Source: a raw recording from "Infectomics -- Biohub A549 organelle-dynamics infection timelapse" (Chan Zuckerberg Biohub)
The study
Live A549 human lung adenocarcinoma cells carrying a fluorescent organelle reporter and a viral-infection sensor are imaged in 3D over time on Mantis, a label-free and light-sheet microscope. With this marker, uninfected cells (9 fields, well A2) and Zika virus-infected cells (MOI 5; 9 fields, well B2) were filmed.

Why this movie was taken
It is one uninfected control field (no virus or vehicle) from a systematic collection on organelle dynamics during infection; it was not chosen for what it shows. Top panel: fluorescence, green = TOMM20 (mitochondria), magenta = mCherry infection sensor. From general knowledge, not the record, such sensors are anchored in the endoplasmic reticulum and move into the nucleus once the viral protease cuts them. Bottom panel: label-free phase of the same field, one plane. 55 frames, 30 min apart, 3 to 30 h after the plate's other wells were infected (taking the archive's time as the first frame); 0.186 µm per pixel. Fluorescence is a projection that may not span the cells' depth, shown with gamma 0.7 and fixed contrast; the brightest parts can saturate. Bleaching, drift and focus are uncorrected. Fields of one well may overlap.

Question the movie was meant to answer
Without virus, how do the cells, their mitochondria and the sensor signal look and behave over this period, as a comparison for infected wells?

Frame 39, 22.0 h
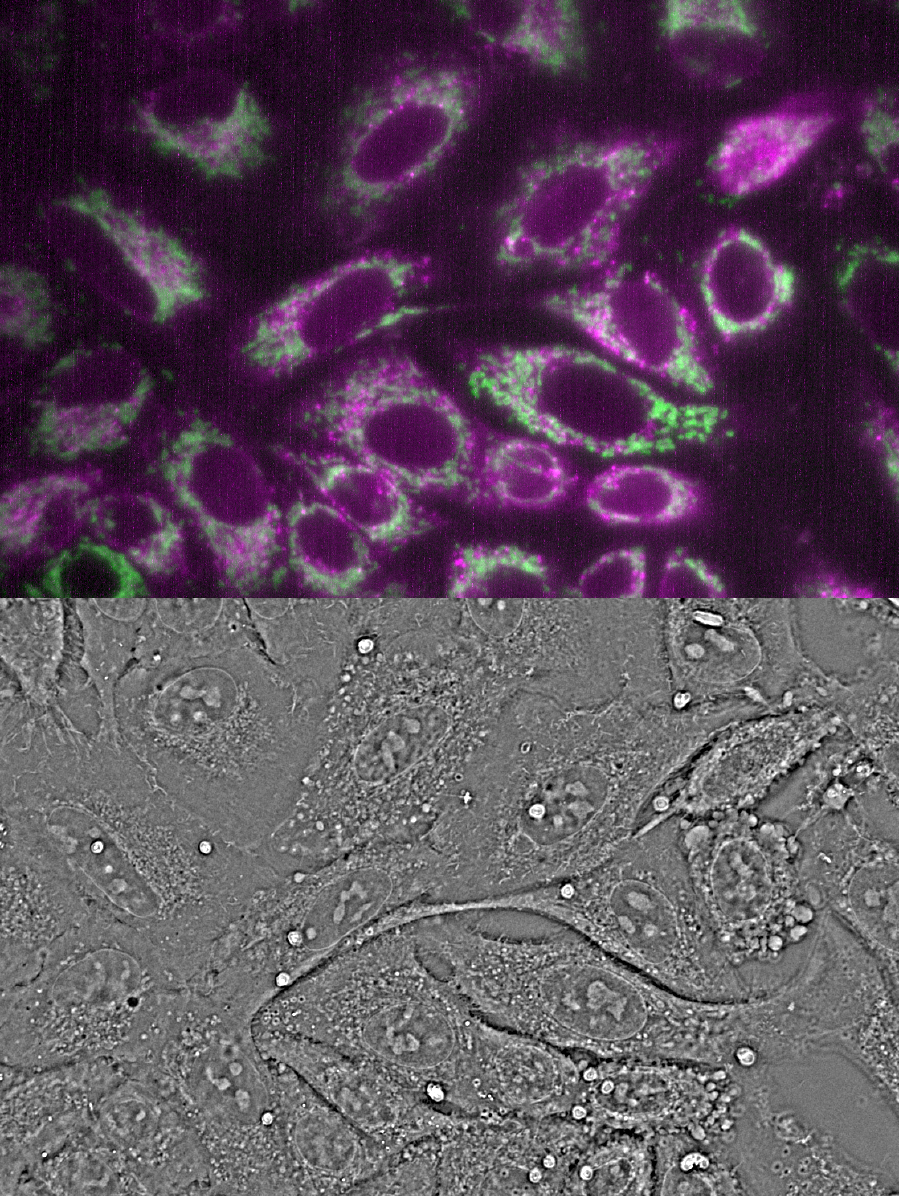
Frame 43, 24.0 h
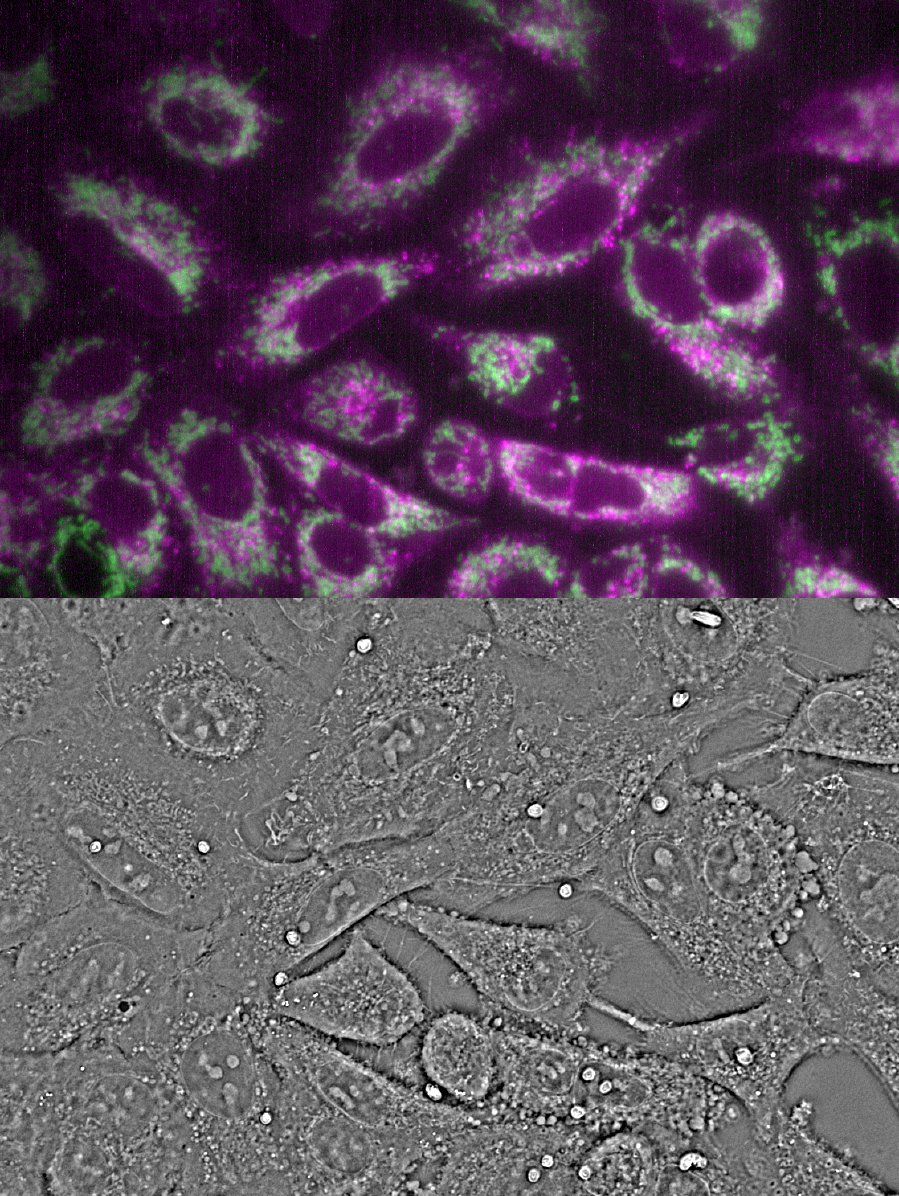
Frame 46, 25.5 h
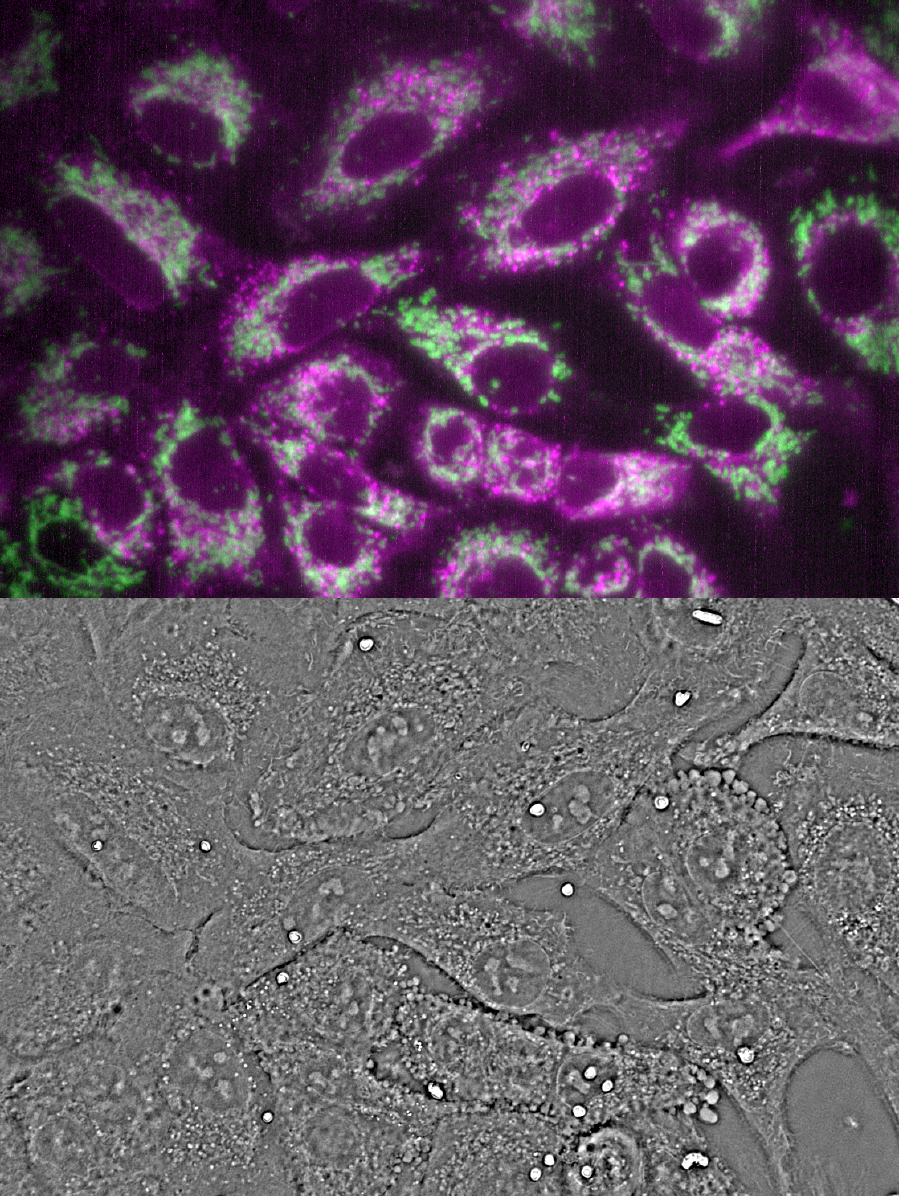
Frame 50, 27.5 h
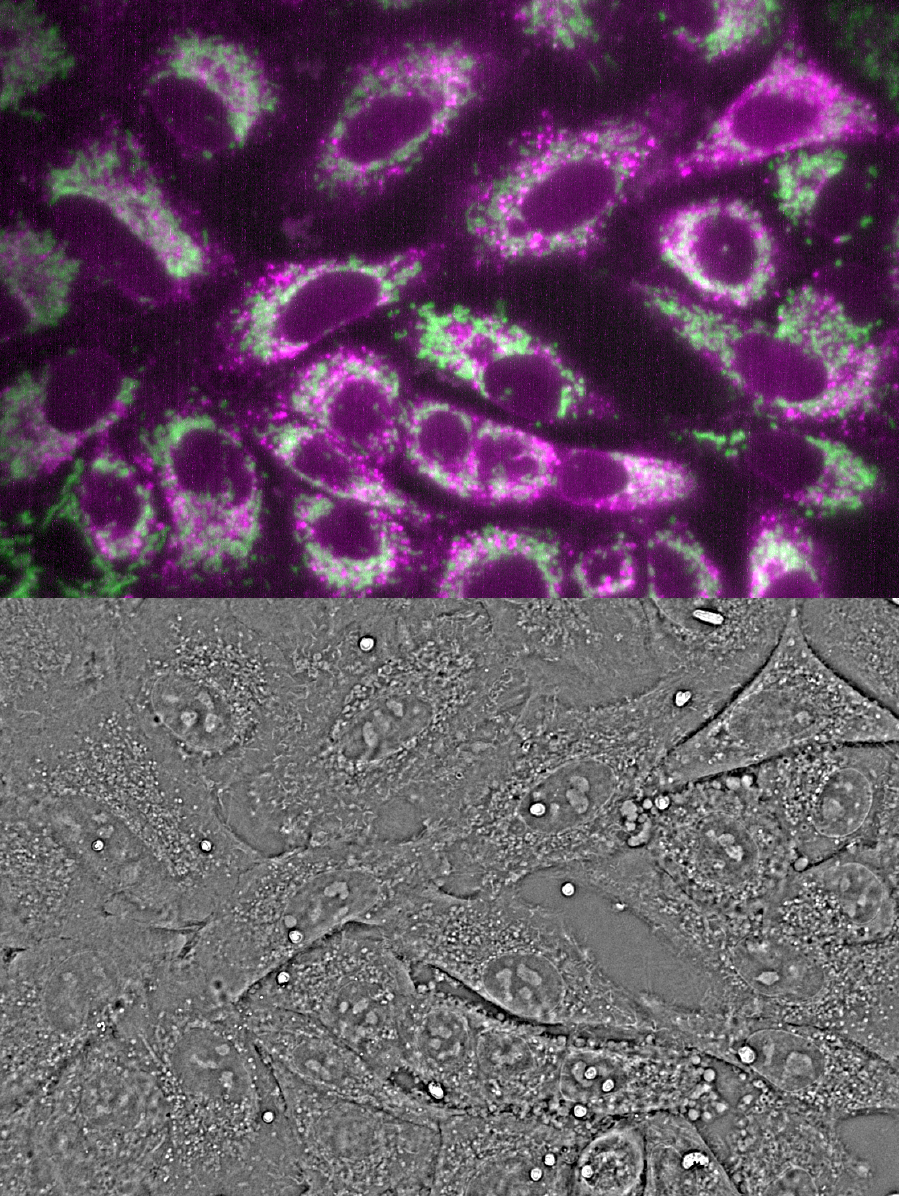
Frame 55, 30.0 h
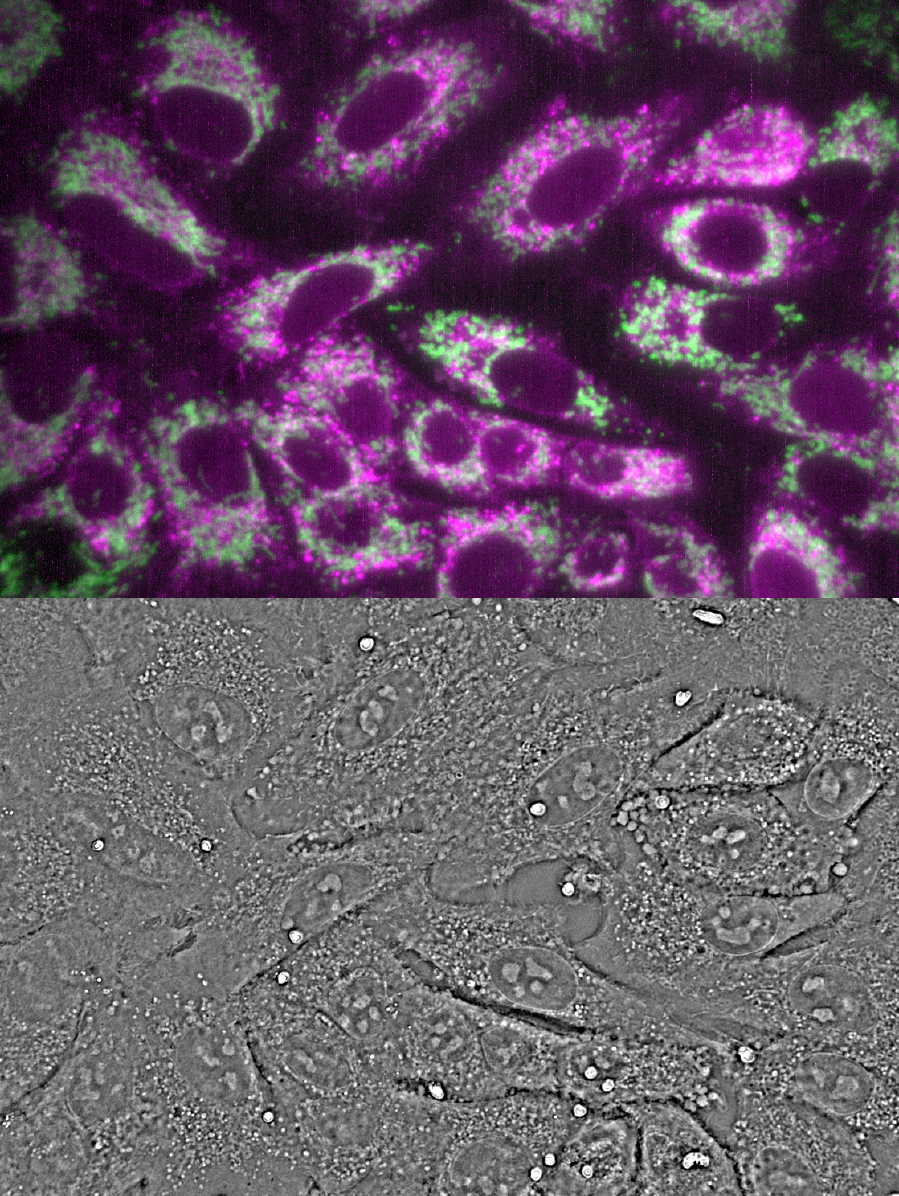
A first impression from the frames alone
Possible micronucleus: a small round body keeps its place beside the nucleus after division. Frames: from about 22 h a small circular body, rimmed and dimly filled with sensor and free of mitochondria, lies against the nuclear tip. It is visible again at 23, 26, 28, 29 and 30 h in the same relative position. The notes do not mention it. This cell was born at about 17 h. Known: a lagging chromosome can form a micronucleus with its own envelope, which may rupture and trigger innate signalling. Inference: a sensor fill like that of the main nucleus would suggest that part of the nuclear haze is truly nuclear, and a micronucleus could confuse automated nuclear scoring. A vacuole or large endolysosome is an equally simple explanation.

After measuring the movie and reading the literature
A probable micronucleus beside one newborn nucleus
After an uninfected lung cancer cell divides, one of its two daughters carries a small, smooth, rimmed body against its nucleus for about 11 hours; it looks more like a micronucleus than a fluid-filled vacuole, but no DNA label was recorded, so this is not proven.

The tests that would settle identity (DNA dye, lamin, z-stack) are not available here, and the sensor test suggested by the first reader came out against a nucleus-like fill. What follows concerns one body in one of two daughters of one division.

A cell near the top centre of this uninfected field divides at 16.5-17 h. Its right-hand daughter then carries a small round body at the lower-left pole of its nucleus. A phase outline starts at 19.0 h and is clear by 20 h. A mitochondria-free hole is found there in 19 of 20 frames from 20.5 to 30 h, the longest of 3,400 tracks in five movies, with a detector calibrated on this body. It is about 3-4 µm wide. None was seen in four frames each of the mother and the sister.

The projection could create a false hole in TOMM20, and blur certainly affects the sensor level. It is unlikely to create the body, because phase, a single plane, shows a rim at the same place. The averaged pictures only sharpen what single frames show. The single plane could however hide a neck to the nucleus.

In phase the body has a thin rim, a line dividing it from the nucleus and, in frames 33-43, a smooth interior. True vacuoles in one infected cell are almost black with thick halos (track median 38; body 101). Together with timing after division, this favours a micronucleus, about 65% (inference). A joined bud or bleb is the main rival, then a vacuole with dense contents.

Several measurements go against this reading. Body phase is below the nuclear median in 20 of 20 frames, though inside the middle half of nuclear values in 17. In frames 44-48 its texture is nearly as coarse as cytoplasm (0.89) and some pixels are near black. Sensor is 1.8 times the nucleus from frame 38. About 12-15 of 172 control holes had as strong a rim and about 15 were as smooth. Sensor fill decides nothing either way, since vacuole lumens overlap their own nucleus.

DNA content, origin from a lagging chromosome, rupture and signalling are untested; division was too coarsely sampled.

The record does not mention such bodies. The nearest paper opened, PMC2851613, already shows micronuclei forming at mitosis and being kept for up to one cell cycle in HeLa; A549 micronuclei are also scored routinely. What remains is one probable, unlabelled example. No second was recognised among the tracks viewed in four other movies, which gives no frequency.

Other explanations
1. Nuclear bud, bleb or lobe still joined to the nucleus: about 17%. For: contact throughout; the TOMM20 hole opens into the nuclear gap in frames 33-35 and 44-48; blebs typically form within 12 h of mitosis and can be long-lived. Against: a line divides the two in phase at frames 34-43. A neck outside the single phase plane is not excluded.

2. Vacuole, macropinosome or swollen endolysosome: about 12%. For: round; phase below the nuclear median in 20 of 20 frames; near-black pixels in frames 44-46. Against: the vacuoles of one cell in field_B_2_002002 are almost black with a thick halo (TOMM20-defined track median 38; body 101). The individual spots of 19-57 in a check were picked as dark minima, so they are biased low. This control is one cell in an infected well; a protein-rich or out-of-plane vacuole remains possible.

3. Gap between mitochondria or projection effect: about 3%. Against: the rim in a separate single-plane phase image coincides with the hole, and the hole persists.

4. Lipid drop, engulfed debris or particle: about 3%. The fixed bead near x 538, y 212 stays put and is bright, whereas the body shifts position between frames and is not bright. That it follows the nucleus was judged by eye; nuclear motion was not tracked.

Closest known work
Nearest: PMC2851613 (opened in passages). HeLa H2B-GFP time-lapse: micronuclei form just after mitosis from lagging chromatids or bridges and are stably maintained for up to one cell cycle; nuclear buds also occur. Same: timing and persistence. Differs: chromatin label, HeLa, hydroxyurea. Left as new: only one unlabelled probable example in an untreated A549 reporter cell.

PMC9968706 (opened in passages): HeLa H2B-GFP; persistence was the commonest fate (74.7-88.9%). Differs: genotoxic agents, DNA label.

PMC5590931 (opened in passages): micronuclei scored in A549, control and ozone, fixed cells. Differs: not live.

PMC13761373 (opened in passages): nuclear blebs; supports the bleb rival.

PMC8605325 (opened in passages): micronuclear membrane stability; no rupture readout here.

PMC12914761 (opened in passages): label-free phase of nuclei and organelles; micronuclei not mentioned in the passages returned.

PMC7502055 (not opened, abstract): etoposide-induced micronuclei mostly persist.

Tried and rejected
Nucleus-like sensor fill as evidence: came out against, and vacuole lumens overlap their nucleus. First hole detector: threshold too high, found nothing, not even the known body; recalibrated on the body and rerun. Lagging chromosome at frames 28-29: not resolved, uninformative. Other long-lived or strong-rimmed holes: those viewed looked like gaps between mitochondria or cells, vacuoles or bright debris. Frame 1 vacuole coordinates in a check missed and were not used. Not run: blind scoring of the phase line, a combined-signature count in the 172 controls, tracking of body against nucleus. An earlier draft gave 3,360 tracks; the correct sum is 3,400.

